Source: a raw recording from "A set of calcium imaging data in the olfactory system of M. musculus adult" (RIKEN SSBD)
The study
In vivo two-photon GCaMP imaging of the adult mouse olfactory system (sensory neuron cell bodies, their axon terminals in glomeruli, mitral/tufted cell dendrites and cell bodies), comparing activity during nasal airflow and during odors at several dilutions.

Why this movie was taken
It is one trial of many in that comparison. It films olfactory bulb glomeruli (mitral/tufted cell dendrites, inferred) in a living mouse; GCaMP variant not recorded. Odor: benzaldehyde 1:2000 (inferred from file label 'bz2000'). Artificial sniffing, one cycle per 0.6 s (inferred). Stimulus times are not recorded; onset at about 43 s is inferred from sampled trials of the series, offset unknown. Both panels show the same 461 x 24 µm strip, 0.66 µm per pixel, enlarged 3x. Top: gray fluorescence, lightly smoothed. Bottom: dF/F against the mean of 36-41 s, 4 µm blur: black no change, red +30%, yellow +80%, white +150% or more, blue -25%, cyan -50%. 271 frames, 0.103 s apart, each the mean of 3 scans, covering 36.0-63.9 s of a 70 s recording. No motion or bleaching correction; detector offset not subtracted.

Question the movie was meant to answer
Does fluorescence in this strip change during the trial, when and where, and does it vary with the sniff cycle?

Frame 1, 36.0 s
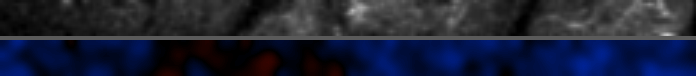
The strip crosses several olfactory bulb glomeruli, where the axons of sensory neurons sharing one odorant receptor converge and release glutamate onto mitral and tufted cell dendrites. GCaMP, inferred to be in those dendrites, brightens as calcium enters during synaptic drive and spiking. Juxtaglomerular interneurons shape this output by inhibition, so a glomerulus can be excited or suppressed. Patches of textured neuropil, probably dendritic tufts of separate glomeruli, are divided by dark oblique gaps that could be glomerular borders or blood vessels. The brightest filaments and spots are probably thicker dendrites or strongly labelled processes; resting brightness also depends on expression, so it does not rank activity.

Artificial sniffing draws air through the nose about every 0.6 s. In other work, airflow alone drives about half of glomeruli, to different degrees, because sensory neurons differ in mechanosensitivity with the receptor they express [PMC13116878]. The trial asks how benzaldehyde, expected near 43 s, changes that background.

Now the dendrites are in their pre-odor state. Calcium is 7-9% below its 36-41 s mean in the rightmost tuft and in the neuropil right of the bright central process, about 5% low at the far left, and at its mean in the stretch between. One frame cannot tell the trough of a sniff-driven rhythm from noise or slight tissue movement.

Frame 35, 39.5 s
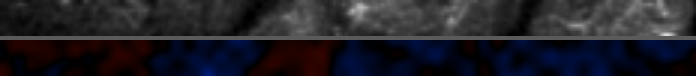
Before the expected odor, airflow already drives some of these glomeruli once per sniff. In the rightmost tuft, dendritic calcium crests about every 0.6 s (36.2, 36.8, 37.4, 38.1, 38.6 and 39.3 s), rising 3-10% above its mean and sinking 5-9% below between crests. The neuropil right of the bright central process and the tuft left of the first broad dark gap rise at the same moments, but more weakly and less regularly. Each inhalation probably releases a small glutamate volley, from mechanosensitive sensory axons or from odorants in the room air, and calcium then partly clears. Sideways tissue movement at the sniff rhythm is negligible, and the far-left tuft shows no such rhythm, so it is not a brightness change common to the strip; small focus changes remain possible.

The dip at 38.4 s in the right half of the strip is largely a trough of this rhythm, though slight movement also blurs that frame.

The far-left tuft changes more slowly, from about 5-9% below its mean near 36.8 s to 7-9% above it around 38.1-38.4 s, then back close to its mean. The rise fills its neuropil and stops at its right edge, as expected if one glomerulus shares its input, but this dim tissue is also the noisiest.

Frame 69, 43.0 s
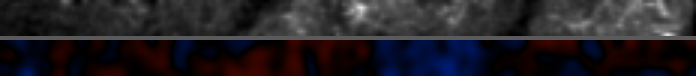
The glomeruli are still in their pre-odor state, and airflow keeps driving several of them together. The rightmost tuft crests near 39.8, 40.4, 41.1, 41.7, 42.2 and 42.9 s, by 3-10% above its mean, with troughs of 4-9% below between them. The neuropil right of the bright central process and the tuft left of the first broad dark gap crest with it, within a few hundredths of a second on average. Such tight alignment is expected if one pressure or airflow pulse reaches mechanosensitive sensory neurons of many receptor types at the same time. The general dip at 40.1 s falls in a trough of this shared rhythm.

Slower changes are smaller and differ between glomeruli. The tuft left of the gap runs slightly high from 41.5 s, its crests reaching 9-11%, while the far-left tuft rises only 3-4% from 41.3 to 42.2 s without a rhythm. The neuropil right of the bright central process sinks to 4-9% below its mean between crests from 42.5 s. Spontaneous input, local inhibition or slight focus drift could cause these shifts. They stay within earlier fluctuations, so no benzaldehyde response is evident yet.

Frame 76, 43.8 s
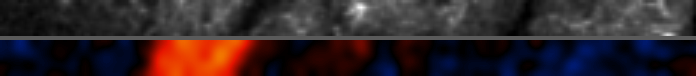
One glomerulus has just been strongly excited ahead of its neighbours. Its dendrites, in the neuropil just left of the first broad dark gap, stay within about 6% of their mean through 43.6 s, then jump to roughly 40% above it by 43.8 s. A rise within about 0.1 s that fills the whole tuft suggests a synchronous volley of glutamate from sensory axons sharing one receptor, probably amplified by coupling among the tufts.

Timing alone does not make this an odor response. In a companion recording of the same strip, an increase in nasal airflow excites this tuft, both parts of the middle neuropil and the rightmost tuft together, also at 43.8 s. Here the first tuft rises alone, while the others stay within 5% of their means or slightly below. That selectivity, rather than the onset time, points to benzaldehyde, though only one frame shows it so far and an airflow change may accompany the odor.

The rightmost tuft passes through one more airflow-driven cycle, from 7% below its mean at 43.1-43.2 s to 8% above at 43.4 s and 4% below by 43.8 s. The far-left tuft stays near or slightly below its mean.

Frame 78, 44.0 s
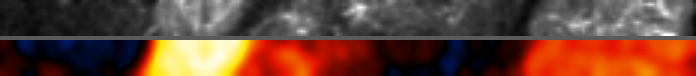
The stimulus now excites several glomeruli in sequence. In the first, just left of the broad dark gap, dendritic calcium climbs from roughly 40% above its mean to about 90% at 43.9 s and 115-140% at 44.0 s. The rightmost tuft and the neuropil just right of that gap join about 0.1 s later, reaching roughly 35-45% and 25-45%. Their filaments brighten in place, which argues against tissue movement. The middle neuropil's rise peaks around its own processes, away from the gap, so scattered light from its bright neighbour cannot easily explain it all.

The order is more telling than the excitation itself. In the companion airflow recording all these areas, and also the neuropil right of the bright central process, rise in the same frame; here that last area is still at its mean. Benzaldehyde therefore probably advances the first glomerulus and delays or blunts others, while a change in airflow could supply part of the drive to the later ones. In other work, inhalation-linked glutamate input differs in onset latency between glomeruli responding to the same odorant [PMC8059884], so the stagger could begin in the sensory axons, and local inhibition could add to it. The far-left tuft stays near its mean.

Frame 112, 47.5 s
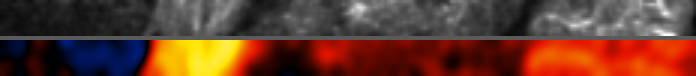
The response peaks and then adapts, at a different rate in each glomerulus, while every inhalation still marks it. The strongest tuft, left of the broad gap, rises beyond the 150% display limit, to roughly 175% above its mean at 44.6 s, and by 47.5 s swings between about 65% and 85%. The rightmost tuft peaks near 95% at 44.8 s, then swings between 32% and 54%. The neuropil just right of the gap peaks near 40% at 44.6 s but is within 5-8% of its mean by 47.5 s. The neuropil right of the bright central process joins late, at 44.6 s, and peaks near 40% at 45.4 s, although airflow alone excites it at once and more strongly in the companion recording. Odor-evoked inhibition or weaker sensory input could hold it back.

Drive now arrives out of step: within each 0.6 s cycle the strongest tuft crests about 0.1 s before the rightmost, and the neuropil right of the bright process about 0.1 s after it. Receptor adaptation, presynaptic inhibition and interneuron feedback could all lower the response, but most areas also decay during sustained airflow, so the decline need not be odor-specific.

The far-left area splits: its outer part rises 7-9% until 45.5 s, while the part nearest the strongest tuft sinks gradually to about 7% below its mean.

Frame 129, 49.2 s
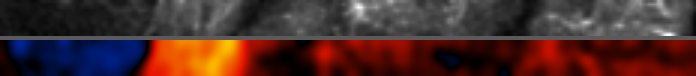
Three glomerular regions follow the sniff cycle, each at its own phase, while their stimulus response fades. Calcium in the rightmost tuft crests near 47.7, 48.3 and 48.8 s. The strongest tuft crests about 0.1 s earlier, near 47.6, 48.2 and 48.7 s, and the neuropil right of the bright central process about 0.1 s later, near 47.8, 48.4 and 49.0 s. Each inhalation probably delivers a new glutamate volley, and calcium decays before the next. These lags are a shift of phase, not a reversal, and they rule out a brightness change shared by the strip. They are absent in the companion airflow recording, where the same areas crest together, so benzaldehyde most likely spreads the timing. The neuropil left of the bright process is only faintly modulated.

Comparing low points alone, the rightmost tuft falls from about 32% above its mean at 47.4 s to 12% by 49.2 s, while the strongest goes from 65% to about 44%. Adaptation or inhibition could explain this. The far-left area remains about 7-9% low in its part nearest the strongest tuft. A decline of similar size during airflow alone makes it weak evidence for odor-specific lateral inhibition, and bleaching remains possible.

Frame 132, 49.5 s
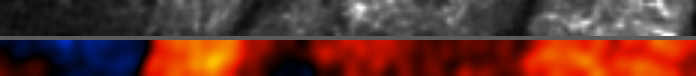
A fresh sniff-driven volley, most likely, is reaching the glomeruli at different times. In the rightmost tuft, dendritic calcium climbs over three consecutive frames, from roughly 12% above its mean to 35-40% at 49.5 s. The tuft still recovers within a sniff: its low points had faded, but its sensory input had not ended. The rise is nearly synchronous across the tuft, somewhat larger in its left part, and its filaments brighten in place, which makes sideways movement unlikely, though not a focus shift.

The strongest tuft leads, reaching about 63% on average, and 70-80% on its brighter side, at 49.3 s and easing while the rightmost is still rising. The neuropil right of the bright central process, by contrast, sags to about 4% at 49.3 s and recovers to 14% by 49.5 s, so it lags the rightmost tuft. This order, strongest tuft, rightmost tuft, middle neuropil, matches the order at stimulus onset and the cycles just before. It would fit differences in receptor sensitivity, odor arrival or local inhibition. The single change in the middle neuropil is small, but its repetition makes noise an unlikely explanation.

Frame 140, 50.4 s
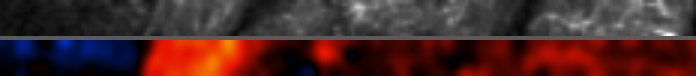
Three glomerular regions keep their calcium locked to the sniff, at different phases. In the rightmost tuft, GCaMP falls from about 38% above its mean at 49.5 s to 18% at 49.8 s, returns to 36% at 50.1 s and falls again to 13% by 50.4 s. Peaks and troughs each repeat after about 0.6 s, the inferred sniff period, so each inhalation probably renews the glutamate drive and calcium partly clears before the next.

The strongest tuft dips at 49.7 s, peaks near 60% at 50.0 s and drops to about 40% by 50.3-50.4 s, leading by roughly 0.1 s. Receptor sensitivity, odor arrival or local inhibition could set the order; a brightness change common to the strip could not, though local focus shifts might contribute.

The neuropil right of the bright central process crests later, at 49.6 s and 50.2-50.3 s, by 10-16%. The far-left area stays about 8% low in its part nearest the strongest tuft without a clear rhythm, so any loss of drive there looks sustained.

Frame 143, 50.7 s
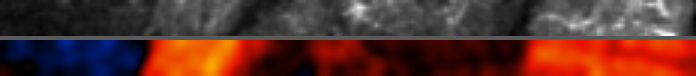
Another sniff-driven volley, most likely, recruits the same glomeruli in the same order, so their phase difference looks reproducible. In the strongest tuft, dendritic calcium rises first, from about 40% above its mean to 51% at 50.5 s. It crests near 54% at 50.6 s, 0.6 s after its last crest, and is easing by 50.7 s. The rightmost tuft is still at its trough at 50.5 s, then climbs to about 26% and 35% over the next two frames, lagging by about 0.1 s. Its filaments brighten in place.

That level is close to the tuft's previous two crests, so its sensory drive is no longer clearly declining from sniff to sniff. Fast adaptation may have settled while the stimulus persists, although airflow alone could sustain much of this rhythm. The strongest tuft is still losing ground, its crests falling from about 63% at 49.3 s to 54%.

The neuropil right of the bright central process is near its mean at 50.5-50.6 s and recovers only slightly by 50.7 s, consistent with its later phase. The part of the far-left area nearest the strongest tuft stays about 8% low through the cycle.

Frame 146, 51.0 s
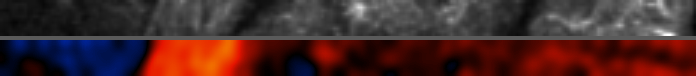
The glomeruli are now between volleys, probably clearing dendritic calcium as glutamate drive wanes after the inhalation. In the rightmost tuft, GCaMP eases from 35-50% above its mean to 30-45% at 50.8 s, then drops to roughly 20-30% and 10-20% by 51.0 s, 0.6 s after its last trough. Neuropil between the brighter filaments returns almost to its mean. Inhibition from juxtaglomerular interneurons may hasten this fall, though indicator decay alone could set its speed.

The strongest tuft falls less, to about 35-50%, and is nearly level over the last two frames. If both share one GCaMP, its higher floor suggests input that persists between inhalations, or slower calcium clearance.

The neuropil right of the bright central process rises to roughly 10-15% at 50.8-50.9 s while the rightmost tuft is falling, then fades. A third late crest strengthens the case for a separate sniff phase, despite its small size. The neuropil left of that process does not clearly share it, so the middle stretch may contain more than one glomerulus.

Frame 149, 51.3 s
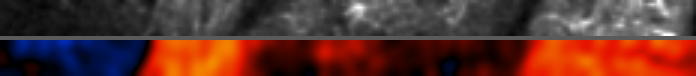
A third consecutive inhalation, most likely, drives the same two glomeruli in the same order, so the lag looks like a stable feature of this response. In the strongest tuft, dendritic calcium jumps from about 40% above its mean to 53% at 51.1 s, holds through 51.2 s, 0.6 s after its last crest, and eases by 51.3 s. The rightmost tuft starts more slowly, reaching only 19% at 51.1 s, then climbs to 32% and 37%. Its whole width rises together, with a larger amplitude in the left part, perhaps because synaptic input or dendrites are unevenly distributed there.

That level matches the tuft's previous crests, so its adaptation from sniff to sniff still appears to have settled. Its sensory axons probably recover enough between inhalations to release similar glutamate each time.

The neuropil right of the bright central process sags to within about 3% of its mean at 51.1-51.2 s and turns up by 51.3 s, fitting its later phase. The part of the far-left area nearest the strongest tuft remains about 8% low.

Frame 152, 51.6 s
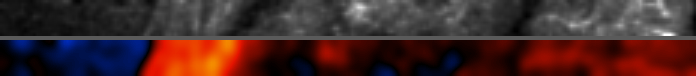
Both driven glomeruli clear calcium after the inhalation, and the leading one is already being re-excited while the other is still at its low point. In the rightmost tuft, GCaMP falls from about 37% above its mean to 29% at 51.4 s, 19% at 51.5 s and 14% by 51.6 s, 0.6 s after its last trough. Its bright filaments and the neuropil between them fall with the same time course, so dendrites of different caliber show no measurable difference in clearance here; GCaMP decay may set the pace for both.

The strongest tuft sinks only to about 30-35% at 51.5 s, then turns up to 43% at 51.6 s, so its lead appears at the trough as well as the crest. Probably a new volley reaches it before its dendrites finish clearing the last, which would help keep its floor high.

The neuropil right of the bright central process again rises weakly, to 7-9% at 51.4-51.5 s, then fades: a fourth late crest, supporting its separate phase. The part of the far-left area nearest the strongest tuft stays about 8% low.

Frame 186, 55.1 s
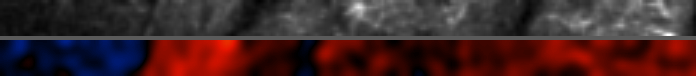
The driven glomeruli keep following every sniff while their drive slowly wanes. Dendritic calcium in the strongest tuft crests at about 48% above its mean near 51.7 s and at 40% near 54.7 s, and its low points slip from 29-32% to 22% by 55.1 s. The rightmost tuft's crests hold near 32-35% until 53.0 s, then fall to 25-27% at 54.3-54.9 s, while its low points drift from about 14% to 5-10%. The settled state was therefore a slow decline shared by both tufts, not one confined to the strongest. Receptor adaptation, presynaptic inhibition or falling odor concentration could explain it; slight focus drift or bleaching could contribute to a change this small and shared.

The order within each sniff persists: the strongest tuft leads the rightmost by about 0.1 s, and the neuropil right of the bright central process lags by about 0.1 s, still cresting by 8-12%. Its drive thus holds steady while its neighbours' declines. A phase order that survives this many sniffs could serve as a timing code even as response size falls. The part of the far-left area nearest the strongest tuft stays 6-9% low.

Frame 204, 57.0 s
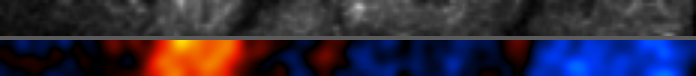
The sustained response breaks down, probably because the stimulus is ending, though its offset time is not recorded. The last full cycle comes at 55.3-55.5 s, when dendritic calcium reaches about 41% above its mean in the strongest tuft and 24% in the rightmost. The rightmost tuft then falls through its next expected crest, to 5% below its mean at 56.0 s and 21% below by 57.0 s, with almost no sniff rhythm left. Its fall below the reference is not peculiar to odor: in the companion airflow recording it also drops, to about 15% below, near the same time. Reduced airflow, sensory adaptation or lingering inhibition could follow either stimulus; the loss of rhythm is deeper here.

The neuropil right of the bright central process fires one strong crest at 56.0 s, 17% above its mean and filling its tuft. It arrives where the pre-odor rhythm would place it rather than at the later odor phase, as if a delay imposed during odor had just been lifted.

The strongest tuft sinks to 10% at 56.1-56.3 s, then climbs to 37% at 56.7 s and 49% at 57.0 s. No such rebound follows airflow alone, so lingering odorant, a sensory off-response or release from inhibition are candidates. The far-left area returns to near its mean. Slow focus drift may contribute to the smaller changes.

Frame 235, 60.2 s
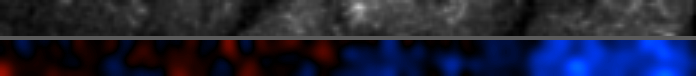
The strongest glomerulus completes a long after-response that still follows the sniff, while the rightmost stays silenced. In the strongest tuft, dendritic calcium reaches about 76% above its mean at 57.2 s and a peak of 96% at 57.7 s, with further crests of 87% at 58.3 s and 61% at 58.8 s, then falls to 33% at 59.1 s, 20% at 59.7 s and about its mean by 60.2 s. Crests every 0.55-0.6 s mean that inhalation still gates it. Lingering odorant, or sensory axons still excitable by airflow, could therefore sustain it more simply than a free-running discharge after release from inhibition; changing inhibition might set its slow rise and fall.

The neuropil right of the bright central process also keeps its rhythm, near 57.3, 57.9, 58.5 and 59.0 s, around a level 5% below its mean. Its phase is the pre-odor one again. Artificial sniffing has therefore not stopped.

The rightmost tuft nevertheless holds about 19-24% below its mean with ripples of only about 1%, compared with 7% before odor. Since sniffing continues, its silence reflects something local to that glomerulus: adapted sensory axons, weaker airflow or lingering inhibition. In other work, suppression of mitral/tufted calcium was usually accompanied by reduced glutamate input [PMC8059884], which favors a sensory cause.

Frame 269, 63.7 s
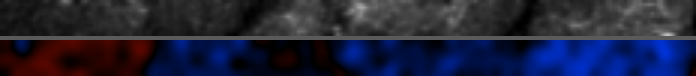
The glomeruli settle into a post-response state in which airflow again drives the silenced tuft. In the rightmost tuft, small crests return about every 0.6 s from 60.8 s (61.5, 62.0, 62.7 and 63.3 s), with ripples of 3-4%, about half their pre-odor size. Its level meanwhile eases from about 20% below its mean to 9-18% below. Sensory axons are probably recovering their response to each inhalation, although reduced airflow or lingering inhibition could still hold the tuft down. The neuropil right of the bright central process crests with it, within a few hundredths of a second, around a level 4% below its mean. The spread of phases seen during the odor has thus closed, as expected if benzaldehyde had set it.

The strongest tuft goes from about its mean to 5-9% below, with little rhythm; adaptation, lost airflow drive or slight bleaching could contribute.

The far-left tuft drifts from near its mean to 4-9% above it, dipping at 61.9 s and briefly reaching 12% in part at 62.7 s, and stops at its right edge. A similar late rise follows airflow alone and similar fluctuations preceded the stimulus, so rebound from odor-evoked inhibition is not needed; spontaneous input or slow drift would suffice.

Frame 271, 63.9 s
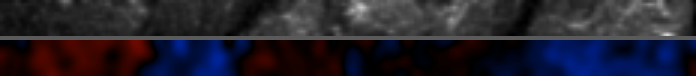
The glomeruli end the movie on the rising side of one more sniff. Over these 0.2 s, calcium in the rightmost tuft eases from 14% to 9% below its mean, and in the neuropil right of the bright central process from 7% below to about its mean. The two rise together about 0.6 s after their last crest, so a small airflow-driven volley, most likely, is reaching both at once. The strongest tuft stays 7-9% low and the far-left tuft about 5% raised, so a brightness change common to the whole strip is unlikely.

The rightmost tuft is thus still below its pre-odor level about seven seconds after its drop, although it follows the sniff again. Because it also ends about 14% low after airflow alone, this undershoot need not be an effect of benzaldehyde; slow receptor recovery, weaker airflow than before the stimulus or some bleaching could explain it.

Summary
Olfactory bulb glomeruli receive glutamate from sensory axons sharing one receptor; mitral/tufted dendrites, the inferred GCaMP site, report that drive after local inhibition shapes it. Before odor (36-43.6 s), airflow already drove the rightmost tuft by about 7% and its neighbours more weakly, all in step, once per 0.6 s sniff. At 43.8 s the tuft left of the broad dark gap was excited within about 0.1 s and reached roughly 175% above its mean by 44.6 s. The rightmost tuft followed about 0.1 s later, peaking near 95%; the neuropil just right of the gap reached 40%, and that right of the bright central process joined only at 44.6 s. Responses adapted at different rates while every sniff still marked them, now at separate phases. After 55.5 s the rightmost tuft fell to 19-24% below its mean, whereas the strongest rebounded to 96% at 57.7 s, still rhythmically, then faded by 60.2 s. Sniff-locked ripples, back in step, returned in the rightmost tuft from 60.8 s.

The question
Yes: fluorescence changes, selectively by glomerulus, and it varies with the sniff cycle before, during and after the stimulus. Compare 36.0 s with 44.0, 50.7, 55.1, 57.7 and 63.9 s. Before the stimulus the sniff-driven tufts crest within about 0.04 s of each other. During it the strongest leads the rightmost by about 0.1 s and the neuropil right of the bright central process lags by about 0.12 s. Afterward that neuropil and the rightmost tuft realign. The far-left area shows little or no rhythm.

A companion recording of the same strip with increased airflow shows what odor adds. Airflow alone excites the same glomeruli at 43.8 s, but all at once; they crest in step throughout, and the rightmost tuft later falls about 15% below its mean. Excitation, its timing and the undershoot are therefore not odor-specific. The staggered onset, the phase spread, the larger response of the strongest tuft and its after-response are better candidates for benzaldehyde. Stimulus and airflow times are unrecorded and this is one trial of each, so causes remain inferred.

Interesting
1. Odor spreads the phases of glomeruli that airflow drives in step. In other work, glutamate input onset differs between glomeruli given one odorant [PMC8059884]; local inhibition could add to it. I am confident of the order, less of the cause. Vary concentration and airflow across repeats, with sensory-terminal recordings.

2. As the rightmost tuft falls silent from 56.0 s, the strongest fires a long after-response that keeps the sniff rhythm, and airflow alone evokes none. Lingering odorant or continued sensory drive fits this more simply than a free-running rebound, but the mechanism is open. Record odor and airflow valves, vary odor duration, and block GABA receptors locally.

3. The neuropil right of the bright process responds later and less than to airflow alone (42% against 68%), then gives one strong crest as the stimulus ends. Odor may suppress or delay its airflow drive and then release it. Confidence is moderate. Compare blank trials and average repeats. The far-left area's 5-8% dip occurs in both recordings, so it is weak evidence for odor-evoked lateral inhibition.

